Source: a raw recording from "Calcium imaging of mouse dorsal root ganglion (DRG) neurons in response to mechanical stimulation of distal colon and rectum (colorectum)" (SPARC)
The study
The authors remove the mouse colorectum with its spinal nerves and DRGs still attached, keep them in warm Krebs solution, stimulate the colorectum mechanically and then chemically, and image whole ganglia to find which sensory neurons respond and where they lie.

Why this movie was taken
It is one of many recordings, made across ganglia from T12 to S1 and several mice, to survey responses to colorectal stimuli. This is the T13 ganglion of mouse 20200828 (zymosan group). The stimulus is probably graded distension (steps from 15 to 60 mmHg), inferred from the file name; onset times are not recorded. VGLUT2 sensory neurons express GCaMP6f (brighter when calcium rises); only a small share of a ganglion's neurons serve the colon. Left: widefield fluorescence, reduced in size. Right: the same field, aligned, showing each spot's rise over baseline relative to its surroundings (black none, white 6%), lightly smoothed; it hides field-wide changes, and focus shifts, movement or debris can light it up. The 158 frames are one in 5 of 788, so brief events can be missed. No time stamps (complete recordings of this series last about 30 to 35 s) and no scale.

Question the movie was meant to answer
Do any neurons in this ganglion change calcium during colorectal stimulation, and if so, which and when?

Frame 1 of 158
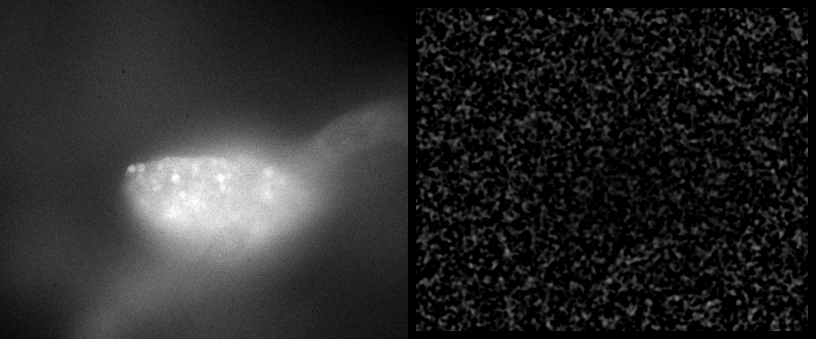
The T13 ganglion houses the cell bodies of sensory neurons whose axons run out to the body and, centrally, toward the spinal cord; here it is an oval swelling with a paler nerve or root leaving each end. Colonic afferents sense stretch at endings in the gut wall. From other work, distension opens mechanosensitive channels there, and the resulting spikes travel along the axon and can invade the soma, where voltage-gated calcium channels open. GCaMP6f in the VGLUT2 neurons reports that calcium entry as brightening, rising over tens to hundreds of milliseconds and fading more slowly. The probable graded distension therefore asks which somata receive colonic input and at roughly what pressure, with perhaps only a few responders expected.

At this moment the ganglion appears to be at rest. A handful of round somata stand out along one margin and within the body, against a haze from deeper, out-of-focus neurons. Their brightness may reflect indicator level, depth or resting calcium, so it does not by itself indicate firing. The rise map holds only fine grain, weaker over the bright ganglion where photon noise is proportionally smaller, and no soma-sized spot, so no individual neuron is detectably above its baseline.

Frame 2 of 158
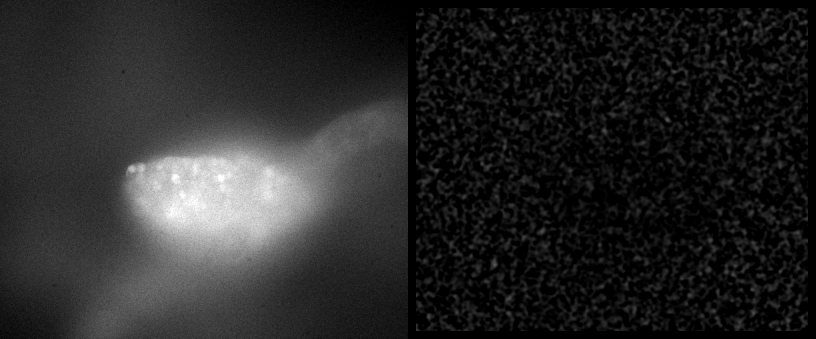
The T13 neurons stay at rest over this interval, probably about 0.2 s if this recording has the usual length of its series. That would be long enough for GCaMP6f to begin brightening in a soma invaded by a burst of spikes. Yet the same round somata along the margin and within the ganglion keep their brightness, and the rise map shows no soma-sized spot. Its grain is weaker than before and rearranged, as expected of noise rather than of calcium entering particular cells.

The simplest reading is that no resolvable neuron is firing strongly enough to load its soma with calcium, either because distension has not begun or because its pressure is still below the threshold of any colonic afferents here. A single spike, or activity in a deep, blurred neuron, could still go undetected, so this is a quiet baseline and not yet evidence that the ganglion lacks colonic neurons.

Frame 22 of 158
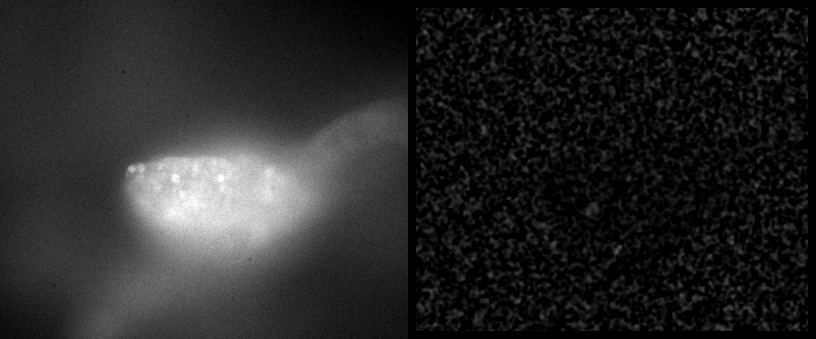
One neuron near the middle of the ganglion fires a short burst and then recovers. Its soma brightens abruptly at frame 6, climbs to about 5% by frames 9 to 10, is still clearly raised at frame 14 and has sunk into the noise by about frame 17. If the recording has its series' usual length, the visible rise lasts close to 2 s. The uneven climb over several frames suggests a few spikes or small groups of spikes adding calcium, and the fade is GCaMP6f reporting its clearance, with a half-life of about half a second. Because the spot stays fixed while the brighter somata show no rise, movement, a focus shift or passing debris is unlikely.

This could be a rapidly adapting colonic afferent answering an early stretch, but one isolated event with no known stimulus onset could equally be spontaneous or come from a neuron serving another tissue. A second, more diffuse patch elsewhere in the ganglion builds over frames 19 to 22 to little more than 1%. It may be a deeper, out-of-focus neuron firing weakly, but it is too faint to count as a response. The patch near the lower edge at frame 22 lies on thin structures there that brighten briefly about once a second, which points to slight movement.

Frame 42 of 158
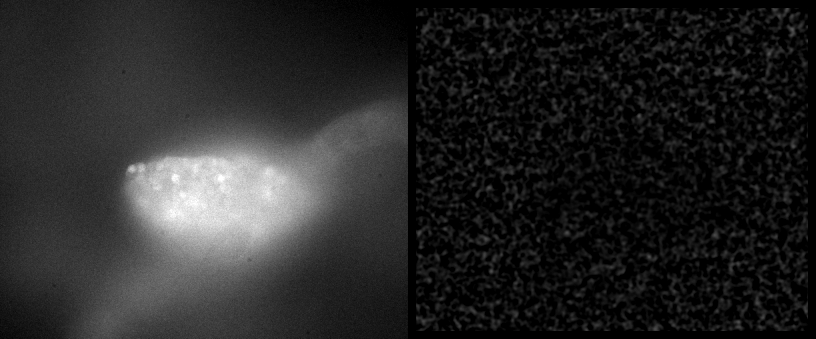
The neuron that fired around frame 9 probably fires again, weakly, near the end of this interval. After roughly 2.5 to 3 s of rest, if the recording has its usual length, its soma brightens by about 2% between frames 37 and 38 and stays slightly raised through frame 42. The rise is barely visible in any one frame, but it persists for about five frames at the same spot as the first burst, which chance would rarely produce. An abrupt step followed by a slow fade fits one or very few spikes; in lumbosacral ganglia from the same kind of preparation, somatic GCaMP6f could resolve individual spikes (PMC6513768).

The diffuse patch seen at frame 22 fades by frame 25 and does not return in this interval, so it remains a doubtful second neuron. The bright marginal somata keep their resting signal. No neuron shows the calcium rise lasting many seconds that a resolvable slowly adapting afferent would be expected to show under strong, steady stretch. Distension may not have started, may be below threshold, or may reach few neurons here, and a second weak burst still does not tie this cell to the colon.

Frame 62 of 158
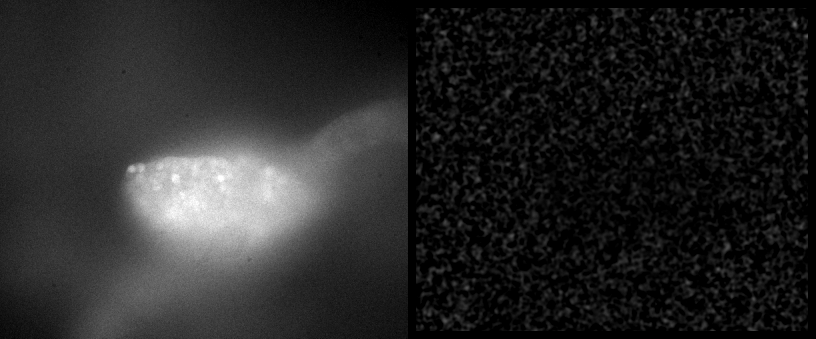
The same mid-ganglion neuron fires another short burst while the rest of the T13 population stays quiet. Its soma is at rest from frames 43 to 54, brightens at frame 55, reaches about 4% at frame 56 and is still visible at frame 59 before it sinks into the noise at about frame 61. At the usual recording length this transient lasts a little over 1 s. It is centred on the spot of the earlier rises to within about a tenth of a soma's width, so a single cell is the simplest explanation, although a neuron directly above or below cannot be excluded in widefield. It is larger than the rise at frame 38 and smaller than the one at frame 9, as expected if bursts of differing spike number load the soma with differing amounts of calcium.

A thin oblique streak near the lower margin at frames 55 and 59 recurs about once a second. Its shape and rhythm fit a slight, regular movement rather than a neuron. The bright marginal somata keep their resting signal. Nearly 40% of the recording has now passed without several neurons being recruited together, so either strong distension has not begun or few resolvable cells here respond to it.

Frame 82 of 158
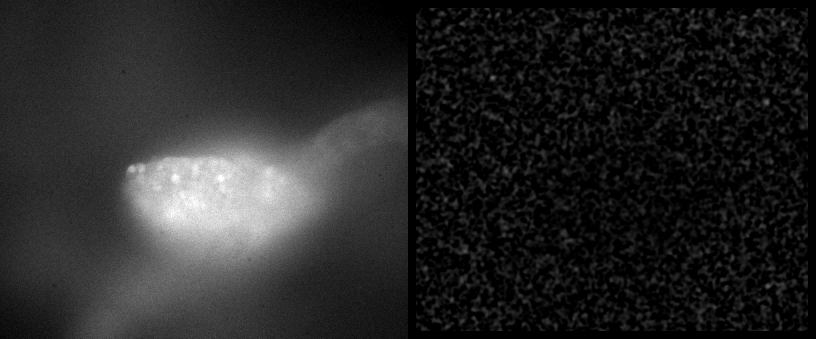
The mid-ganglion neuron fires yet another short burst, while the rest of the T13 population stays quiet. Its soma is at rest at frame 69, jumps by nearly 3% at frame 70, fades gradually through frame 74 and is lost by about frame 76. At the usual recording length the rise is visible for about 1 s. Calcium that steps up within one sampled frame and then only declines fits one or a few closely spaced spikes followed by clearance.

The location matches the transients at frames 9, 38 and 56, so probably one cell made all four. Their onsets are unevenly spaced, about 6 to 7 s, then 3 to 4 s, then about 3 s apart, and their sizes do not grow steadily. This fits irregular firing, either spontaneous or driven by brief movements of the gut wall, better than a response that climbs with pressure. The bright marginal somata hold their resting signal. Past the midpoint, nothing indicates sustained, pressure-graded firing or recruitment of several neurons.

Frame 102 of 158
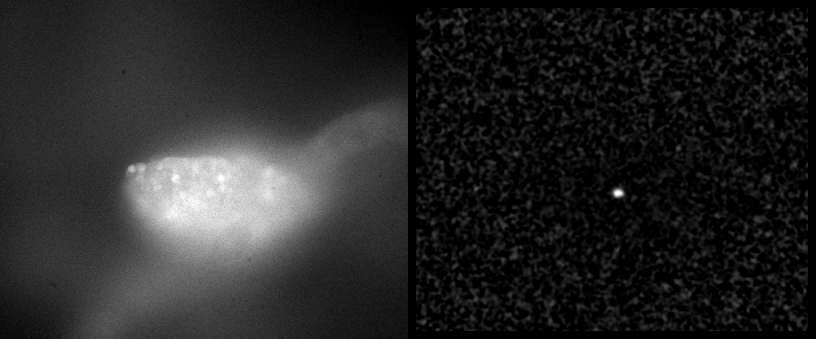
The mid-ganglion neuron is now firing strongly, the clearest response so far. Its soma is at rest at frame 96, rises by about 2% at frame 97 and climbs in steps to nearly 9% at frame 101, with the signal levelling near 8% at frame 102. If the recording has its usual length, calcium builds for about 0.8 to 0.9 s. That fits a train of spikes, each adding calcium faster than the soma clears it, better than a single spike; levelling would follow once entry and clearance come into balance. The signal stays compact and fixed, and neighbouring bright somata show no rise, which argues against movement or noise.

The centre of the signal matches that of the four earlier transients, so this is most simply the same neuron, which until now fired only brief bursts. It could be a colonic afferent whose threshold has just been crossed, but spontaneous firing or input from another tissue remains possible without a known stimulus onset. The faint oblique streak near the lower margin at frame 95 belongs to the regular slight movement already noted. No other neuron joins in, so recruitment here remains sparse.

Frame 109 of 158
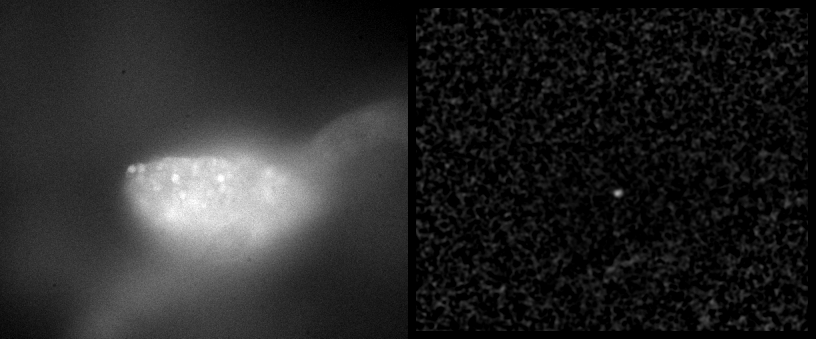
The mid-ganglion neuron sustains its firing for a short time and then stops or slows. Calcium in its soma holds at about 8 to 9% through frame 105, with no higher peak, then falls to about half by frames 108 and 109. At the usual recording length the plateau, reached at frame 101, lasts roughly 0.8 to 1 s and the signal halves in about 0.7 s. A plateau means that calcium entry and removal were nearly balanced, so the cell probably kept spiking until about frame 105. The fall then reports calcium being pumped out or taken up by organelles while GCaMP6f releases what it held.

The fade is a little slower than after most of the brief bursts, which fits a larger calcium load or a few late spikes. If distension is still applied, the neuron is adapting; if it has just been released, the neuron simply lost its drive. The movie cannot separate these or exclude spontaneous firing. No other soma joins in, and the faint oblique streak near the lower margin at frames 108 and 109 is again the recurring slight movement.

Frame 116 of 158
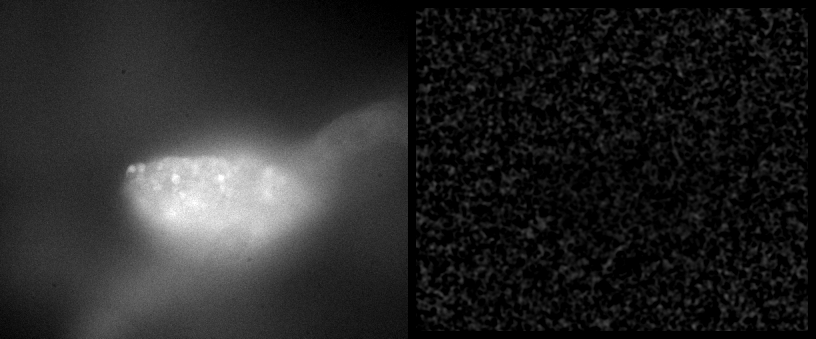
The firing neuron near the middle of the ganglion returns to rest as its calcium falls back to an undetectable level. Its soma is still clear at frames 110 and 111, weaker at 112, only faintly raised at frames 113 to 115 and level with the noise at 116. At the usual recording length the whole transient, from its onset at frame 97, was visible for nearly 4 s, with the fall from the plateau taking about 2 s. No rebound interrupts this fall, so the neuron probably stopped firing, or nearly so, while calcium was cleared and GCaMP6f unloaded; a small residue could remain below the noise.

A slowly adapting afferent under steady, suprathreshold stretch would be expected to keep its calcium raised, so this ending fits an adapting neuron, a released stimulus or a spontaneous burst. No second soma takes over, leaving this single cell as the ganglion's only sustained responder so far, with its colonic origin still unproven.

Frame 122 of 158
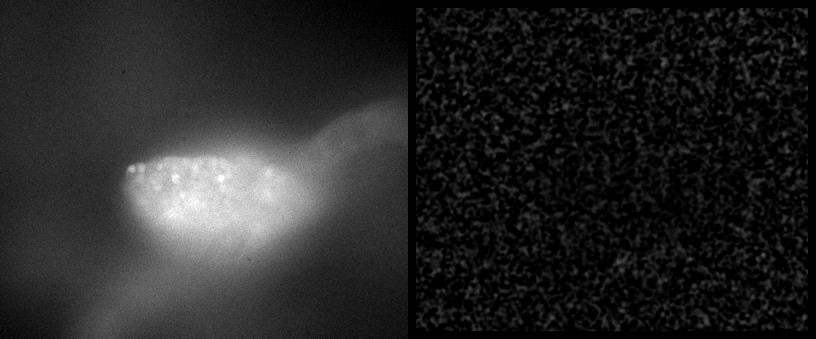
The T13 neurons stay at rest for roughly another 1.2 s, if the recording has its usual length. The mid-ganglion neuron that fired from frame 97 shows no new calcium rise, and no other soma stands above the noise. The faint patches along the lower margin at frames 118 to 119 and 122 lie where the oblique streak appears. They come and go at its regular interval of about a second, so slight movement explains them better than a neuron.

A pause of this length says little by itself, because the same neuron was silent for about 2 to 6 s between its earlier bursts and then fired again. If distension is still applied, the neuron has adapted or its spiking is too sparse to load the soma detectably; if pressure has fallen, it has simply lost its drive. Neither possibility has brought in a second resolvable neuron.

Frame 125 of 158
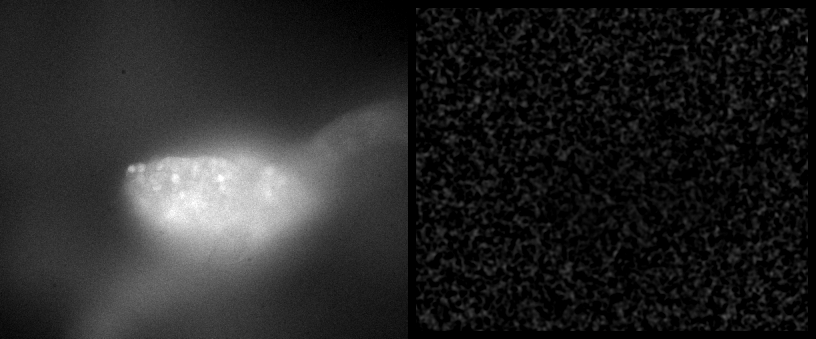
The T13 neurons remain at rest over about another 0.6 s, if the recording has its usual length. The mid-ganglion neuron that fired from frame 97 shows no renewed calcium rise, and no other soma stands above the noise.

The only change is the oblique streak near the lower margin, which is sharp at frame 123 and nearly gone by frame 124. This is one beat of a regular rhythm. The thin structures there have brightened about every 4.7 frames, close to once a second at the usual recording length, while the neuron's bursts have come irregularly and without keeping step with it. A line-shaped, rhythmic signal along an edge fits the ganglion being moved very slightly, perhaps by pulses from the perfusion pump, better than calcium in a soma. Brief activity in a bundle of axons is unlikely to be so regular. The apparent rate could be misleading, because only one frame in five was kept, and nothing here ties the movement to distension.

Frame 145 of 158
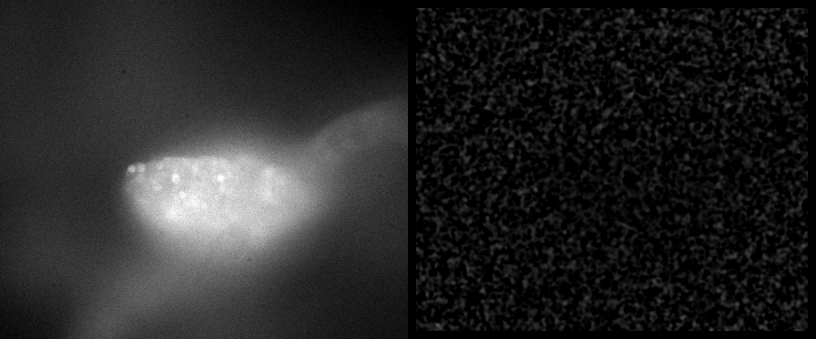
The mid-ganglion neuron fires another short burst and recovers, while its neighbours stay quiet. Its soma is at rest at frame 133, brightens by nearly 3% at frame 134, climbs unevenly to about 4% at frame 137, is still raised at frame 140 and sinks into the noise by about frame 143. At the usual recording length it is visible for nearly 2 s, close to the first transient around frame 9 in size and duration and much smaller than the long train from frame 97. The smaller calcium load probably reflects fewer spikes.

Its centre again coincides with that of the earlier transients, so one cell most likely fires in irregular, repeated bursts. A weaker burst after a stronger one does not fit firing that simply grows with rising pressure; spontaneous firing, responses to brief colonic movements, or adaptation fit better. The marginal somata show no rise, so recruitment remains sparse.

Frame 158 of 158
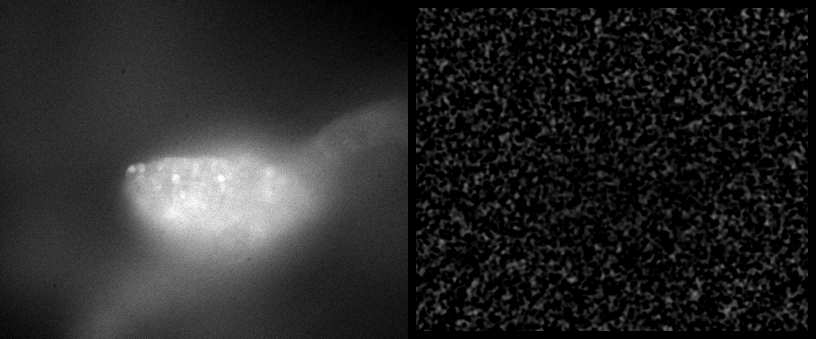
The T13 neurons end the recording at rest, with no soma rising above the noise over roughly the last 2.6 s at the usual recording length. The mid-ganglion neuron shows no further burst after the one around frame 137, and the marginal somata keep their resting signal. The stronger grain at frame 158 spans the empty background as well as the tissue and resembles frame 1, so it is probably an effect of smoothing at the ends of the recording rather than calcium entry.

Overall, one soma produced six calcium rises: five short ones (peaks near frames 10, 38, 56, 70 and 137, about 2 to 5%) and one strong one (frames 97 to 115, nearly 9%). They begin at uneven intervals of about 3 to 8 s, return to baseline in between and recruit no group of neighbours. This pattern fits an irregularly bursting cell more easily than a simple read-out of four rising pressures. It neither proves nor excludes sparse colonic input to T13. Matching the bursts to recorded pressure, or seeing them repeat with each distension, would separate these.

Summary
Sensory neurons in the T13 ganglion carry signals from peripheral endings toward the spinal cord. From other work, gut stretch opens channels in colonic endings, and the resulting spikes can invade the soma and admit calcium, which GCaMP6f reports as brightening. Here most resolvable somata stayed at rest throughout. Times below assume a 30 to 35 s recording.

One neuron near the middle of the ganglion fired repeatedly. Its calcium rose at frames 6 to 16 (about 5%), 38 to 42 (about 2%), 55 to 60 (about 4%) and 70 to 74 (about 3%), resting in between. It then fired strongly: calcium began to rise at frame 97 (about 18 to 21 s), reached nearly 9% by frame 101, held until about 105 and faded into the noise by 116. A last short burst came at frames 134 to 142 (about 4%). Abrupt rises followed by fades that halve in roughly 0.4 to 0.8 s fit groups of spikes of differing number, each followed by calcium clearance. No second soma clearly joined, though a diffuse patch at frames 19 to 24 (about 1%) may be a deeper neuron. The ganglion ended at rest.

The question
The movie answers the question partly. Yes, at least one neuron changes calcium. The strong transient at frames 97 to 115 is unmistakable, and five weaker ones share its centre to within about a tenth of a soma's width, so one cell most likely made all six; the rise at frames 38 to 42 is the least certain. Frames 30, 90, 122 and 158 show the quiet ganglion between and after these events.

Whether the firing was caused by the colorectum is not answered, because the stimulus onset and pressure are unknown. Retrograde tracing finds distal colonic neurons mainly in L6, with far fewer in T13 (PMC11263295), so a lone responder is plausible but so is a cell serving another tissue. Deep neurons, very brief events and field-wide changes could also have been missed, and a recording of the same ganglion at another focus appears to show other active somata, so "one responder" is a minimum.

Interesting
First, the active neuron is not one of the bright resting somata: it is no brighter at rest than its surroundings, and the nearest bright somata show no rise even during its strongest burst. Resting brightness may therefore reflect indicator level or depth more than activity. I am sure of the position, less of the reason. Confocal imaging, with a closing high-potassium pulse to reveal all viable cells, would test it.

Second, the bursts are irregular and unequal. They begin about 6 to 7, 3 to 4, 3, 5 to 6 and 7 to 8 s apart, and the strongest is fifth of six. In lumbosacral ganglia, distension was given as four 5 s steps, and muscular afferents were classed by responding to all four or only to the higher ones (PMC6513768). Six uneven bursts do not fit such a staircase easily, whatever the true frame rate; they suggest spontaneous firing, which calcium imaging has shown in inflamed mice (PMC11017743), or responses to colonic contractions. Confidence is moderate for the pattern and low for the cause. Synchronised pressure recording, stimulus-free controls and cutting the colonic nerve would separate these.

Third, the bursts stay confined to one soma. Colonic inflammation in mice increases gap-junction coupling among satellite glia, and between some neurons, and makes colonic neurons more excitable (PMC4602093). I see no spread to neighbours over six bursts in this zymosan-group mouse, though most bursts were weak. Comparing zymosan and control ganglia, with and without gap-junction blockers, would test it.

